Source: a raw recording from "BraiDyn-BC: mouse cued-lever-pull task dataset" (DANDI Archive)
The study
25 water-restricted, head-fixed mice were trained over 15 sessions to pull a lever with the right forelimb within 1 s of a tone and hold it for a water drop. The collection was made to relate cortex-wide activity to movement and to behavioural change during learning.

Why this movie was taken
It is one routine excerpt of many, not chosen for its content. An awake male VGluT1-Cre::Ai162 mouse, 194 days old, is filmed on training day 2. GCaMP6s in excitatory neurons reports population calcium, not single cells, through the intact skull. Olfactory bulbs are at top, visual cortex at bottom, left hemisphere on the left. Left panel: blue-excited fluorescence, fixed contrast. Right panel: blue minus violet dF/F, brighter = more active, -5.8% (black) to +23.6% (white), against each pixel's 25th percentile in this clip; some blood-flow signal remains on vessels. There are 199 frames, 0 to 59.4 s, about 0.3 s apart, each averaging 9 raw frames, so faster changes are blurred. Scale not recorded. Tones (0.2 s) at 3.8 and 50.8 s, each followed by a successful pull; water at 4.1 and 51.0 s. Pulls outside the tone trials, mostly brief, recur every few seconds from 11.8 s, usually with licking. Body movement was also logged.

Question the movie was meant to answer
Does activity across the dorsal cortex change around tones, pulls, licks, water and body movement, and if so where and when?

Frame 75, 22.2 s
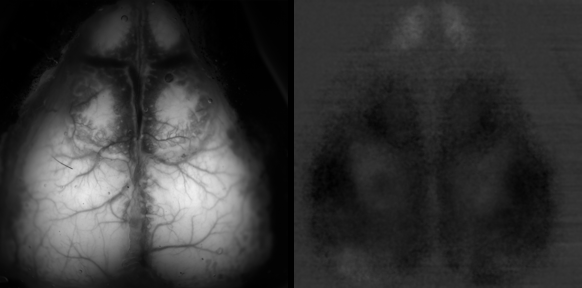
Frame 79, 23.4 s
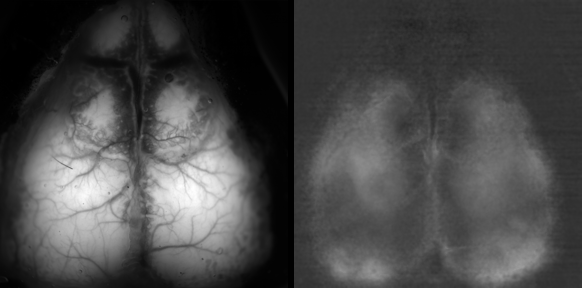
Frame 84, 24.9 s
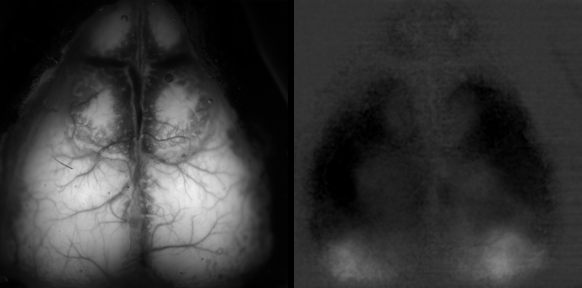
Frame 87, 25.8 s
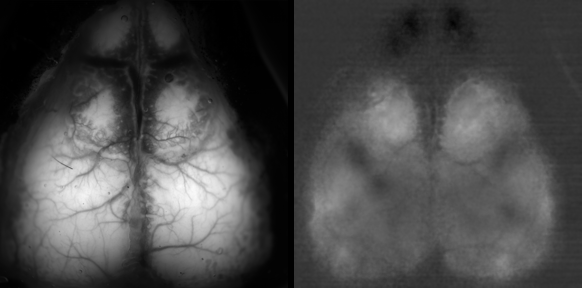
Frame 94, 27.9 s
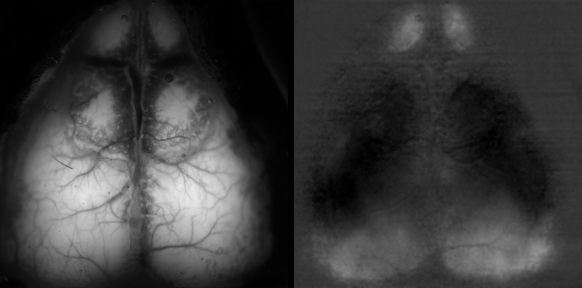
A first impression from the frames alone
Olfactory bulbs dip around pull onset and rebound as the cortical wave fades. Seen: the bulbs are low at 20.1, 25.8, 29.7, 37.2, 42.3, 45.6 and 50.7 s, all near a pull onset, and bright at 27.0-27.9, 34.5, 39.0, 44.1 and 47.4-49.2 s as or after cortex is active. At 40.2 s they are low while frontal cortex is at its highest, so this is not a signal shared by the whole image. Established: bulb activity is strongly shaped by sniffing. Inference: the mouse may pause or slow breathing to pull or lick and then sniff again, or top-down and neuromodulatory input may suppress the bulb. Because pulls recur every 3-4 s, the dip could also be just the end of the previous rebound.

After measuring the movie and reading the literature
Smell-centre activity trails the movement wave
In three mice pulling a lever, the olfactory bulbs brightened after most pulls (51 of 57), usually later than frontal cortex, and were dim when the animal was still; a low point just before the pull was regular in one mouse early in training but not in the others, so it is probably the end of the previous active spell, not a shut-down caused by pulling.

The observation is real. In the main movie both bulbs cycle together (r=0.99) and are uncorrelated at zero lag with frontal cortex. Over 14 pulls they average +6% at -1.8 s, -1% at -0.3 s and +5% by 1.2-1.5 s, while frontal cortex peaks near 0.5 s. At 40.2 s the bulb is in its lowest tenth while frontal cortex is at +18%. Motion, saturation, repeated frames and frame averaging do not produce it. The violet channel could not be examined alone, and no pull follows 8 s of rest.

The robust part is a late rise. In five awake movies from three mice, the bulb rose by over 1% after 51 of 57 pulls and peaked later than frontal cortex in 51 of 57. It was above its median in 34 of 34 strongly moving two-second bins and below it in 43 of 48 still ones. Its best lag behind movement is 0.6-0.9 s; cortex needs 0-0.6 s. In the main movie it falls by 15% between 1.8 and 3.3 s as the animal stops moving, before a tone. The bulb therefore looks like a late member of the same behavioural bout. Movement may only stand for shared arousal: beyond mid cortex it adds nothing in two movies.

The dip as a separate event is weaker. In this mouse it is regular early on: 12 of 14 pulls on day 2 and 15 of 15 on day 1 have a trough nearby, and all 7 day-2 pulls after a gap of at least 3 s follow a fall. But only 6 of 25 such pulls in the other movies do; 13 are flat and 6 rise. The steepest fall keeps to the next pull in the main movie, as mid cortex does 0.7 s earlier, which suggests a bout ending. This tracking fails in mouse 63 and is inconclusive in mouse 61. A lagged cortical model removes most of the dip elsewhere, but fits the main movie poorly (r=0.52) and leaves a marginal remainder (p=0.04, uncorrected). A preparatory pause in this mouse is not excluded.

Sniffing is the likeliest link, but untested. Bulb calcium follows sniffing without odour (PMC3610170, PMC7378796). Pupil-linked arousal competes: the source paper says bulb traces around pulls match pupil dilation. That sentence already covers the late rise. What is left is a lag to movement and one mouse's pre-pull low. Nose and pupil video from the raw files could test both.

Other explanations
1. Breath pause or slower sniffing specifically before a pull or lick. For: 7 of 7 isolated pulls in the main movie, 15 of 15 troughs on day 1. Against: 6 of 25 isolated pulls in the other movies. Untested without respiration. About 17%, in this mouse early in training.
2. Top-down or neuromodulatory suppression by the pull. Against: the fall starts 1-2 s before the pull and the bulb rises from about onset. Untested directly. About 5%.
3. Fixed decay timed only from the last rebound. Against: in the main movie the steepest fall comes 1.6 to 7.1 s after the previous pull. For: in mouse 63 the fall does not track the next pull (slope 0.22, p=0.10) and mouse 61 is inconclusive (p=0.08); windows ending at the next pull also bias the test towards tracking. About 4%.
4. Blood flow, motion, light spill, display scaling or averaging. Against: zero-lag r about 0 with frontal cortex, sharp bulb borders, steady background, blue-only agreement, anaesthetised independence. A violet-channel or breathing-linked blood-volume contribution is not excluded. About 4%. GCaMP6s decay adds to the lag in any account.

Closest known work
Nearest: PMC12307678 (opened, source): same preparation and task; bulb traces around pulls follow a pupil-like time course. Left over here: the pre-pull low point in one mouse, its absence in others, and the 0.6-0.9 s lag behind body movement.
PMC3610170 (opened, passages): in awake head-fixed mice bulb output-neuron population calcium is modulated by sniffing even without odour. Differs: no lever task or cortex imaging.
PMC7378796 (opened, passages): receptor neurons and bulb output lock to the sniff rhythm without odour. Differs: single-sniff scale, no movement bouts.
PMC8007577 (not opened, abstract): changes in nasal airflow reorganise bulb responses; breathing regime is state-specific.
PMC4887653 (not opened, abstract): sniffing, whisking, nose and head movements are coordinated by brainstem circuits.
PMC10936853 (not opened, abstract): rewarded odours inhibit mitral cells; differs, no odour was given here.

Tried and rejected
Motion, saturation, repeated frames, subtraction and averaging artefacts. Trough latency to next or previous pull set aside, since a monotone decay puts the minimum at the window's end; steepest-fall timing shares part of that bias. Negative dF/F was not read as suppression, because zero is each pixel's 25th percentile. Blue-minus-scaled residual cannot reveal a violet signal proportional to the calcium signal. Quiet frames at other times reach floors as low as about -2% in the main movie, against a minimum of -4.9% just before pulls, which goes against the pure floor account there. The bulb mask in other3 covers almost only the left bulb and its dF/F is damped. The movies are 5 awake clips from only 3 mice. Searches found no paper on a bulb dip before forelimb pulls.

